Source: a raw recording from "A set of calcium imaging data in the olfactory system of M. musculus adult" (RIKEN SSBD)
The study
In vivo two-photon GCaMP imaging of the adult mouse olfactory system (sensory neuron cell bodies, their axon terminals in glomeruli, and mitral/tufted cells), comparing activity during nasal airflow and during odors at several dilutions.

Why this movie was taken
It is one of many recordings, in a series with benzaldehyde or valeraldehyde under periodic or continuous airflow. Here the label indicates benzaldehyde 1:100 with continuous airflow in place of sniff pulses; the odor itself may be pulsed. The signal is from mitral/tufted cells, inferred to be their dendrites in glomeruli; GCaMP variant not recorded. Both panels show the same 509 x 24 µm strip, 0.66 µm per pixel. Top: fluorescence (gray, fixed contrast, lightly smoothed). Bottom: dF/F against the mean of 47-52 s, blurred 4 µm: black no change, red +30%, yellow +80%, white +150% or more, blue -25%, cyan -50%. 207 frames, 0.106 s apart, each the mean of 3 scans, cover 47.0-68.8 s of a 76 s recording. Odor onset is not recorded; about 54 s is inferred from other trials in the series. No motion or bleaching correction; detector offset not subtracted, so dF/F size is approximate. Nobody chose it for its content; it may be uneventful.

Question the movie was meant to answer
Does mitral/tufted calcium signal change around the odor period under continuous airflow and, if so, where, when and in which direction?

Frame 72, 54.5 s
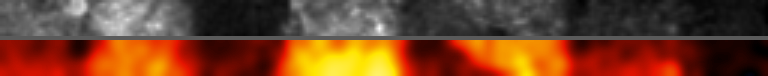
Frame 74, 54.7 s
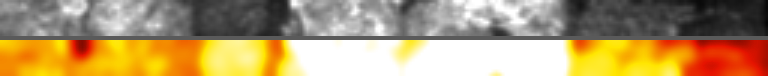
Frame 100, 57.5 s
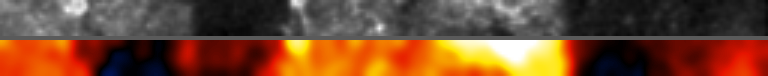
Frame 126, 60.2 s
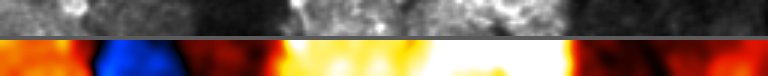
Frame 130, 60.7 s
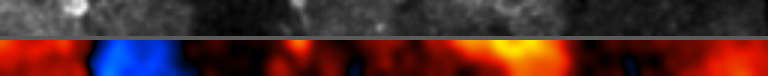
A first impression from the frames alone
One glomerulus switches from excitation to suppression that keeps deepening after the pulses end. Seen: these tufts join the opening volley (about +68%), decline smoothly with almost no 0.6 s pulsing, cross baseline near 58.0 s and reach about -17% at 60.2 s and -37% at 68.8 s, with no rebound. The adjoining outer part stays excited until the pulses end, dips only about 10% and recovers, which argues against bleaching or movement as the main cause. Known: short GABAergic inhibition after a burst normally follows its drive and ends within about a second. Inference: a slow process is more likely. Candidates are benzaldehyde acting as an antagonist or inverse agonist on receptors that carry airflow-evoked input, depolarization block of these sensory neurons by concentrated odor, or tonic inhibition. The missing pulses before the crossing suggest that the input itself was fading. The missing rebound during odor clearance counts somewhat against simple depolarization block.

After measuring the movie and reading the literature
Odor excites one glomerulus, then silences it
In a mouse smelling strong benzaldehyde, one cluster of olfactory-bulb dendrites is excited for about three seconds, then falls below its resting level while the odor is still on and keeps falling for at least eight seconds afterwards, in both of the benzaldehyde trials examined; the cause was not tested.

What cannot be tested here comes first: no movie of sensory terminals, clean air, other dilutions or drugs was available, so the cause is inferred. All six movies appear to show one field of one mouse.

Seen in 2 of 2 benzaldehyde trials: the glomerulus beside the dark gap is excited, loses that excitation within about 3 s although the odor continues, and sinks below rest. In the main movie it crosses baseline at 57.9 s and is 18% below at 60.2 s and 38% below at 68.6 s by the color scale (28% and 55% by the gray panel). In the replicate it crosses at 58.0 s and ends 36% or 53% down. The fall slows but does not reverse in the film. The outer neighbor pulses until odor end, dips briefly and recovers. Drift is under half a pixel, texture stays sharp and the loss stops near the glomerular border. Neither averaging nor excerpting makes such a curve, though the excerpt hides the recovery.

In 0 of 4 valeraldehyde trials does this glomerulus do the same: a brief transient, then modest suppression that lifts at odor end. The benzaldehyde suppression instead deepens after the neighbors' drive ends, so ordinary odor-locked inhibition is a poor account.

Another glomerulus, C, is silenced after valeraldehyde in 4 of 4 trials. Under periodic airflow (2 of 2) its airflow pulses fall to 7-13% and return to 36-51% within 5-7 s, while D keeps 67-97% and the present glomerulus 82-104%.

A test went against the simplest reading. Strong drive alone does not silence: of 18 strongly driven glomerulus-trials, 6 end below -0.2 and 12 do not, and larger peaks do not go with deeper silence. C peaks as high with benzaldehyde, yet ends above rest. Silencing therefore depends on the pairing of odor and glomerulus.

I still favor loss of the glomerulus' own drive by adaptation or block, perhaps in neurons with high affinity for the odor (about 55%). Early onset and near-unmodulated excitation fit, but onset differences are below one frame and affinity was not measured. Slow local inhibition or a dendritic conductance is next. Antagonism alone does not explain the initial excitation. The first reader's slow process is supported; the listed causes are not decided, and the missing-pulse argument is weak because pulses are missing at peak excitation too.

The nearest opened paper, PMC8059884, reports excite-then-suppress responses tied to falling glutamate. What remains new is the long deepening after odor and the loss of airflow pulses in one glomerulus. The likely source paper could not be opened.

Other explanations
1. Tonic intraglomerular or centrifugal inhibition, or a slow K+ conductance in tufts (about 25%). For: slow time course possible; silencing depends on the odor-glomerulus pair, not on drive alone. Against: it must deepen for 8 s after excitation ended and stay confined to one glomerulus. Not excluded.
2. Benzaldehyde as antagonist or inverse agonist at this receptor (about 8%). For: would explain odor specificity. Against: the same odor strongly excites it first, so a second slower ligand action or an impurity is needed.
3. Lateral inhibition following drive to neighbors (about 4%). Against: valeraldehyde suppresses this glomerulus only during odor and it recovers at odor end, whereas the benzaldehyde suppression deepens when neighbors stop. C staying above baseline after benzaldehyde (+0.65) could feed some lateral inhibition and is not excluded as a contributor.
4. Bleaching, focus, movement or blood flow (about 4%). Against: sharp glomerular boundary, stable neighbors, drift at most 0.45 px, odor-specific, and similar pre-odor fluorescence in the two benzaldehyde trials (0.275 and 0.254), so most was recovered between them if focus was the same. Local hemodynamics was not directly tested (no calcium-independent channel).
5. Slow indicator decay gives smoothness, not values below baseline; the outer part falls from +0.64 to -0.11 in about 1.2 s.

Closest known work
NEAREST, opened: PMC8059884, glutamate and calcium imaging on mitral/tufted dendrites in mouse glomeruli. Same: biphasic excite-then-suppress responses in 3.5% (26/748) of glomerulus-odor pairs; mitral/tufted suppression often accompanied by glutamate falling below baseline, attributed to adaptation of sensory input, receptor inhibition or less external-tufted drive. Different: 2-4 s odor, suppression scored only to 0.5 s after offset. Left as new: deepening for 8 s after odor, and loss of airflow pulses in one glomerulus.
PMC8474650 (opened): mitral/tufted adaptation exceeds input; 18/500 output glomeruli changed polarity across repeated pulses, 2/500 had off-activity then suppression. Different: not one continuous crossing within an odor.
PMC4585128 (opened): after 30 s odor, mitral/tufted glomerular responses stay reduced for minutes, recovering by 6 min, attributed to peripheral adaptation. Different: odor responses, not resting fluorescence.
PMC5719977 (opened): mitral cells adapt to continuous odor; cites Patterson, Lagier and Carleton 2013 on odor afterimages (not opened).
PMC7335155 (opened): receptor antagonism in sensory neurons, for mixtures; cites Inagaki 2020 on sensory neuron inhibition (not opened).
PMC5890244 (opened): sister cells of one glomerulus, excitation vs inhibition by ligand strength; no long silence in the passages read.

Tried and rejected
Bleaching, drift, blur, saturation and repeated frames. Lateral inhibition, by comparison with valeraldehyde. 'The strongest drive is followed by the deepest silence': came out against (6 of 18 silenced, 12 of 18 not). 'Missing pulses show the input was fading': pulses are near absent at 55.6-58 s while excitation is large, so saturation or slow drive fits as well. Recovery time: an exponential fit gave 10-14 s toward still lower levels, an extrapolation; recovery is outside the film. Onset order is weak, below one frame. The gray panel's black level is unknown, so two scales are reported. Not possible here: sensory terminals, dilutions, clean air, drugs, a calcium-independent channel.

